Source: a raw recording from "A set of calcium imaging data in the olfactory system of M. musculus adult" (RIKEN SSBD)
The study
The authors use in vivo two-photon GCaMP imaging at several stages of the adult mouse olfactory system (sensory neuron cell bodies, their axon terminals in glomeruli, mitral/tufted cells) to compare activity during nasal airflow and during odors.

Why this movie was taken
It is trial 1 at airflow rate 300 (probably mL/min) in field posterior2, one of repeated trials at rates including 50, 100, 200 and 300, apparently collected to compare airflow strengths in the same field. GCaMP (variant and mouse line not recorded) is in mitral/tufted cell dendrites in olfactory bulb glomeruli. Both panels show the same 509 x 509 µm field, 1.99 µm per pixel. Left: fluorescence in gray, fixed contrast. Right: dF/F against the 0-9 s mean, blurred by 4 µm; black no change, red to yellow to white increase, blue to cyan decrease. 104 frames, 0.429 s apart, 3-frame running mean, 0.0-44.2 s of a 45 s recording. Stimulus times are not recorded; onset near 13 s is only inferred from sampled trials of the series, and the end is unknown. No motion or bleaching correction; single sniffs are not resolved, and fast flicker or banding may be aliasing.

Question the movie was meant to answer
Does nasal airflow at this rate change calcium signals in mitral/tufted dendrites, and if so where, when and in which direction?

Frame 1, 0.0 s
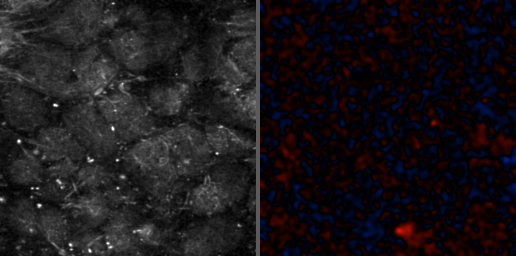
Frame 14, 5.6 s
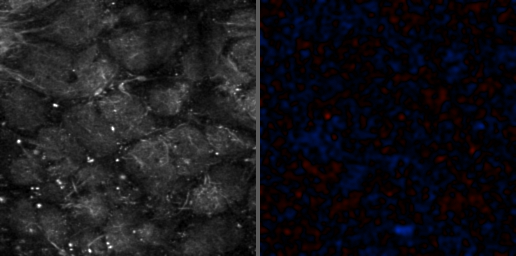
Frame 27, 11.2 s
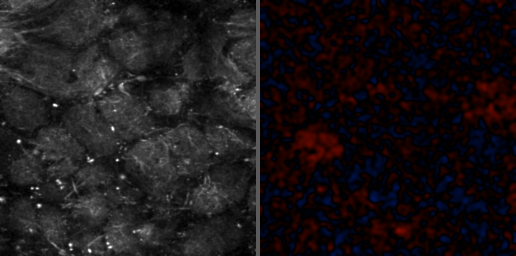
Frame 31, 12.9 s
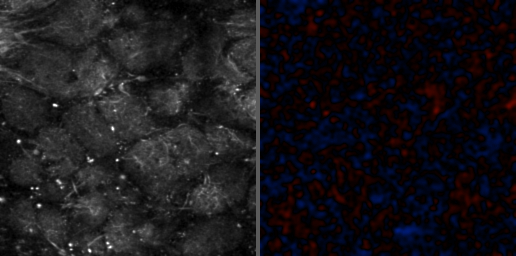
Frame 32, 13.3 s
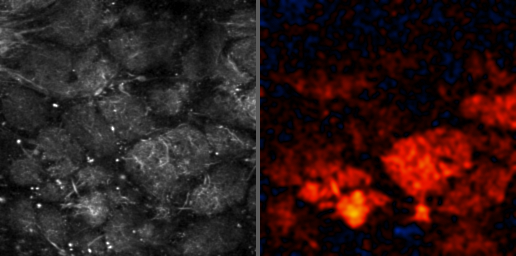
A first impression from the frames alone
Glomeruli active before airflow tend to be those active after it. The small lower-edge tuft (0-2.6 s and 9.4-11.2 s), the left-middle glomerulus (10.3-12.0 s) and the right-edge region (about 11 s) show bouts before onset. The same places are active after airflow and show separate bouts late in the trial. The strongly driven upper-middle and large central glomeruli stay quiet in both periods. Airflow suppresses the lower-edge tuft and leaves the left-middle one near baseline by the end of flow. One inference is that glomeruli with strong ongoing input, perhaps breathing-linked, lose it during imposed flow and regain it afterwards, whereas quiet glomeruli are simply driven. That would account for suppression and after-activity with one property, without needing rebound. The compact glomerulus right of centre, active at 9.9 s but only faintly raised later, is a partial exception.

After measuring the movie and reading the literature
Restless glomeruli stay restless before and after airflow
In one patch of mouse olfactory bulb, the glomeruli that flicker most before an air stimulus also flicker most late in the trial, in six of six movies, but this flicker only loosely predicts which glomeruli stay bright after the air stops, and not which ones light up first.

The link between early flicker and after-flow activity is weaker than the first reader proposed and depends on when one looks. Flicker before flow does not predict the level just after flow (25.7-32.2 s: rho 0.12, p 0.54, interval -0.30 to 0.47), but does from 30 s on (0.46 to 0.49). Breathing, the proposed cause, cannot be tested: there is no trace and sniffs are not resolved.

What is firm is persistence. The bouts named in this movie are present: tuft, left-middle and right-edge rise by 8-14%, while the large central and upper-middle glomeruli barely move. Across 27 regions, flicker before flow ranks with flicker late in the trial in 6 of 6 movies (0.66-0.86 in five, 0.40 at rate 50), and 24 of 27 regions exceed a noise surrogate, which itself gives 0.08. Ranking carries over between trials (0.88, 0.72). Bout times do not repeat. So glomeruli in this one field have their own stable level of ongoing activity. A lag-based measure gave only 0.24, probably because bouts are short.

Flickering regions tend to be less driven by flow (significant in 5 of 6 movies), but tiles show this weakly (-0.15). In the tuft, flow lowers the mean below its pre-onset minimum in 6 of 6 movies and flattens it in 5 of 6; 'mid' does both in 6 of 6. Left-middle flattens in 3 of 6 and others less, so silencing by flow is not a rule for restless glomeruli. The right-edge region is strongly driven by flow, against its proposed place in the group.

After flow, 6 of 13 restless and 2 of 14 quiet regions rise more than 5% (p 0.10). The tuft overshoots its earlier peak by 1.2-2.5 times at rates 200-300, but its mean does not at rate 50 (0.23), so plain recovery is insufficient only at stronger flow.

At rate 50 tuft suppression outlasts most excitation, favouring reduced drive or adaptation. Yet its neighbour lowG and LL2 are still rising then (+10%, +22%), so local inhibition stays possible. Mechanism is untested.

A stable glomerular basal map is already published (PMC13116878), as is baseline-dependent suppression by clean air (PMC6597857); nerve block in rat leaves spontaneous firing (PMC3166066). The probable source paper could not be read. Left as new: the same ranking around an airflow step, and its loose relation to after-flow activity. Limits: one field, one animal, six trials, hand-drawn regions, display-decoded signal and a baseline that hides tonic level.

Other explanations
(a) First reader's single property (lost breathing-linked input, then regained): for - tuft silence in flow, flicker tends to weak or negative flow response, later after-level (30 s on) correlates 0.45-0.49 with flicker, 6 of 13 against 2 of 14. Against - early after-level does not correlate, tuft overshoot at rates 200-300, quiet regions with off responses (left edge, LL2), restless ones without, right-edge strongly driven, asynchronous bouts of 1-3 s. Required test, a breathing trace, does not exist and sniffs are not resolved. About 25%.
(b) Lateral inhibition silences the tuft: at rate 50 the mean over regions is near zero by about 18 s while the tuft stays at -11 to -19% until about 24 s, against inhibition from the strongly driven glomeruli. But 4 of 27 regions are still above +3% then, including LL2 (+22%) and the tuft's immediate neighbour lowG (+10%), so local inhibition from these or from outside the field is not excluded. About 35%.
(c) Reduced drive or adaptation during steady flow: fits a flow-long suppression, untested. About 40%.
(d) Motion or focus: pre-onset shift sd 0.02-0.06 px; tuft-shift correlations -0.49 to 0.33, up to moderate size but inconsistent in sign; a lasting shift of 0.1-0.7 px follows onset. It can make the paired specks and small late signals, not a 20% glomerulus-shaped change. Axial shift cannot be measured. Under 10%.
(e) Shot noise: surrogate gives 0.08. About 5%.

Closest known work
Nearest, PMC13116878 (opened): awake mice, stable glomerulus-specific basal calcium map, affected by nasal airflow, with ongoing fluctuations in high-activity glomeruli; basal level permits graded decreases. Same: stable glomerulus-specific ongoing activity. Left as new: the flicker ranking before and after a brief airflow step in M/T dendrites, and its window-dependent relation to after-flow activity.
PMC6597857 (opened): clean-air inhalation suppresses some M/T cells, and detecting suppression depends on baseline activity. Differs: single inhalations, cells.
PMC8059884 (opened): M/T suppression mostly accompanied by reduced glutamate; spontaneous transients shared by both signals. Differs: odours.
PMC3166066 (opened): rat bulb spontaneous firing persists after olfactory nerve block; counts against necessary nasal input.
PMC7378796 (opened): baseline sniff-locking of M/T cells; no flow-step comparison in the passages read.
PMC3027679 (abstract only): nasal flow rate shapes rat bulbar odour response.

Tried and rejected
Lag-3 autocovariance as a noise-free measure: bouts of 1-3 s are too short, mainly the tuft scores. Gray panel alone: its black point inflates dF/F. Region-size confound: partial 0.88. Noise surrogate: rho 0.08. Motion for the tuft. Shared drive for all bouts: low pairwise correlations. A repeatable event near 11 s: not locked across trials. My first-draft claim that flicker and after-rise are unrelated: withdrawn, because windows from 30 s on correlate. My first-draft upper figure of 3.3 for tuft overshoot: corrected to 2.5. Processing: the 3-frame mean smooths bouts and onset, so single-frame events and exact times are not claimed; the 0-9 s baseline forces the pre-onset mean to near zero, so tonic activity level is invisible and only flicker is measured; averaging four trials did not create the ranking, which is present in each movie; a 44-s excerpt cannot show full recovery. Colour clipping affects strong flow responses only.

